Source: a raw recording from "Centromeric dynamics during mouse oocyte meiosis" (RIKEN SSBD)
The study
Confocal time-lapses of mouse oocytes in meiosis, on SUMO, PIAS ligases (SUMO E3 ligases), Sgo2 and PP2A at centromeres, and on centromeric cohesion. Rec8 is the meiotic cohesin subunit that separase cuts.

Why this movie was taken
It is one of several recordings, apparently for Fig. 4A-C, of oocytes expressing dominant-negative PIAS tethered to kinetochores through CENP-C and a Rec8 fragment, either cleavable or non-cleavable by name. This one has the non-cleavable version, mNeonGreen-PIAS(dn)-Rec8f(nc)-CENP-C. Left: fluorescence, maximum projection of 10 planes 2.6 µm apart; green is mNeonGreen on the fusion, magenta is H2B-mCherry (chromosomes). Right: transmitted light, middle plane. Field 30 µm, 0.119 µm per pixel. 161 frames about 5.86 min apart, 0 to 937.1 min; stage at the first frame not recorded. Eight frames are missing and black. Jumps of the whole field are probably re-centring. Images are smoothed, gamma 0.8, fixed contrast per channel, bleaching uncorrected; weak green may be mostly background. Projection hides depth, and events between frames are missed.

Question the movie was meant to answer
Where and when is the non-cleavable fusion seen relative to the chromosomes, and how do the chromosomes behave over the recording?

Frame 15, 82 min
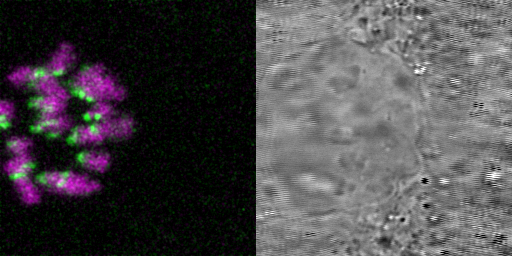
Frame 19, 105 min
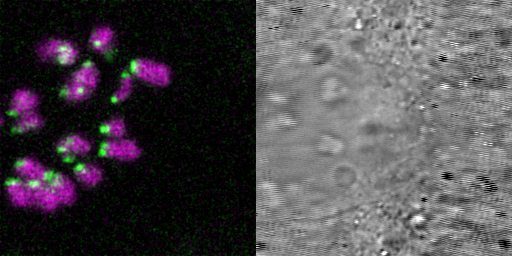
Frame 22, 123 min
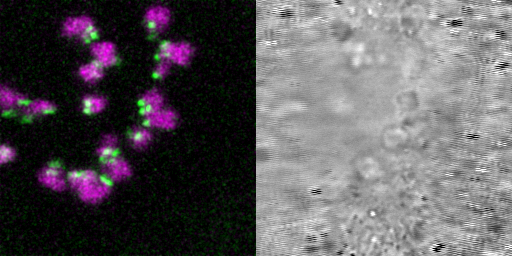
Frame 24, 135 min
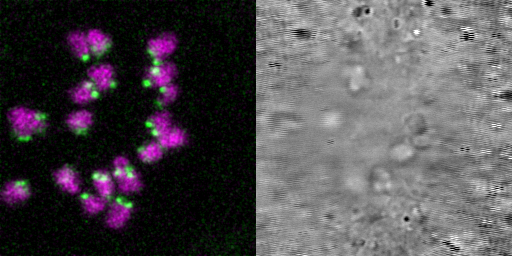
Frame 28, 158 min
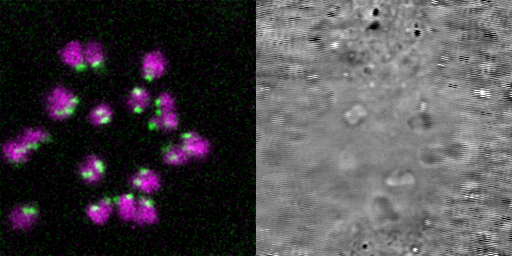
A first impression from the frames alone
Fusion occupancy is high when kinetochores should be unattached and low when they are attached. Frames and notes: fusion relative to H2B peaks at 82 min, before any axis exists. It falls about five-fold as bivalents bi-orient, although cytoplasmic mNeonGreen rises. It recovers in the compact post-anaphase set (504-551 min) and drops by 580 min as chromosomes spread again. The usual reading is a cell-cycle-regulated CENP-C interaction. Inference: the cycle also matches microtubule engagement, so attachment, tension or motor-driven stripping could deplete the fusion. Simple Cdk1-promoted binding does not fit easily, because Cdk1 activity should be high both at the peak and during the long decline. The cleavable version follows a similar course, so separase is not needed to explain it.

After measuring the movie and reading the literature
Kinetochore fusion fades, returns briefly, attachment untested
In all eight oocytes a glowing protein tethered to the chromosomes' attachment sites loads as meiosis starts and then fades; in seven it comes back briefly after the first division, but in none is there a second strong signal when the chromosomes scatter again, so being unattached is not by itself enough to raise it.

The cause of the signal's course could not be tested here: no movie removes microtubules, inhibits CDK1, marks attachment or carries a CENP-C-only fusion.

What is seen is repeatable. The fusion loads around envelope breakdown and declines through meiosis I in 8 of 8 oocytes, cleavable and non-cleavable. The decline is 4.0-6.2-fold by green per H2B but 2.3-4.0-fold by a foci measure, and early peaks are saturated. In 7 of 8 it returns transiently after anaphase, 1.9-2.7-fold over metaphase I. That rebound is weaker by foci, 1.1-1.5-fold in six, with falls in L11 and L48. A simulation holding green per focus constant shows compaction lowering both measures, so projection geometry is unlikely to create the rebound, though the model is simple.

The boldest claim kept is this: in 8 of 8 oocytes there is no second strong signal when chromosomes scatter in prometaphase II, where it is 0.09-0.27 of the first peak (images). An attachment rule alone would predict one. The signal is about equal to metaphase I, since geometry alone predicts 0.82 of it; L5 remains 1.4 times higher. I cannot claim it is lower. Nor does the rebound generally begin under anaphase pulling: its onset precedes the detected anaphase frame in three oocytes and follows it in five. Attachment was inferred from positions, not seen, and a smaller pool of competent fusion could mask a second rise. Attachment may still contribute in meiosis I, where by foci 29-63% of the decline is over by about 150 min, leaving much near bi-orientation.

Cell-cycle state is my preferred account, at about 50%. CDK1 in mouse oocytes rises gradually, plateaus and falls before polar body extrusion (PMC6416240), so the first reader's argument from constant CDK1 is weak. Yet the decline outlasts the rise, L48 lacks a rebound, CDK1 was not measured, and in chicken cells CDK1 promotes CENP-C binding (PMC8942963). Bleaching of a stable bound pool may explain part of the slow decline; rising cytoplasmic green does not exclude it. It cannot explain the return. The PIAS part may itself bind after anaphase, when PIAS is reported to act (cited in PMC12436617).

The nearest paper opened is PMC8942963. What may be new is the course in mouse oocytes, unless the unread likely source, Ding et al. 2018, shows it. In practice the tethered inhibitor is not constant, which matters for interpreting the experiment.

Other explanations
1. Attachment, tension or motor stripping as main control (about 15%). For: meiosis I decline overlaps attachment; by foci only 29-63% of the decline is over about 150 min after the peak (58-86% by integrated ratio), so later loss near bi-orientation is substantial; kinetochores may be detached in the compact rebound set. Within-frame stretch gave no answer. Against: no second strong signal at dispersal in 8 of 8, though attachment was not seen and a shrunken bound-capable pool could mask one.
2. Bleaching of a slowly exchanging bound pool, part of the meiosis I decline (about 35% as contributor). Rising cytoplasmic green does not exclude it. It cannot give the rebound, and the later loss (80 to 20% in 6-18 min) is too fast for it.
3. Projection or compaction as sole cause of the rebound (about 10%). Against: simulation lowers the ratio by 11%; absolute green per set rises in 5 of 8. For: foci rebound weak and absent in 2 of 8. The simulation is simple and does not model depth.
4. PIAS(dn) itself binding centromeres through the post-anaphase SUMO pathway (about 15%). PIAS is reported to be needed after anaphase I (Ding 2018, as cited in PMC12436617). Needs a CENP-C-only control.
5. Separase: not needed for the shared course. Rebound does not differ significantly between versions (4 vs 4, p = 0.06-0.89 by method), but medians lean higher for non-cleavable by most methods and n is small.
6. Depletion of binding-competent fusion or competition with endogenous CENP-C: open.

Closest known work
NEAREST: PMC8942963 (opened, passages). Chicken DT40 FRAP: CENP-C mobile in interphase, less so in mitosis through CENP-A binding, which CDK1 promotes. Same: CENP-C binding changes with the cell cycle. Differs: somatic cells, full-length CENP-C, binding favoured in mitosis. Left as new: the time course of this fusion in mouse oocytes, with a brief return between the divisions (7 of 8), unless Ding 2018 reports it.
PMC6416240 (opened, passages): CDK1 activity in mouse meiosis I; no CENP-C.
PMC8629431 (opened, passages): eGFP-CENP-C and a CENP-C-TEV tether in mouse oocytes; no intensity time course in passages read.
PMC13679647 (opened, passages): mNG-CENP-C quantified in prometaphase I; no I-II course in passages read.
PMC10721191 (opened, passages): CENP-C exchange in Drosophila oocyte prophase.
PMC12436617 (opened, passages): cites Ding 2018; no data on this fusion.

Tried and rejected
Stretch or radius versus green within frames: usable data in two movies, rho(stretch) 0.02-0.33, uninformative. Four analysis settings: decline robust; rebound over metaphase I ranges 0.34-3.18 across settings and movies, the extremes with far background, where L18 falls to 1.43 and cytoplasm is uneven. Claims withdrawn after a check: that dispersed signal is below metaphase I, and that the gain generally starts during anaphase pulling. Also withdrawn: 'no step at bi-orientation', since saturation flattens the early peaks. First script failed while plotting, rerun in a check.

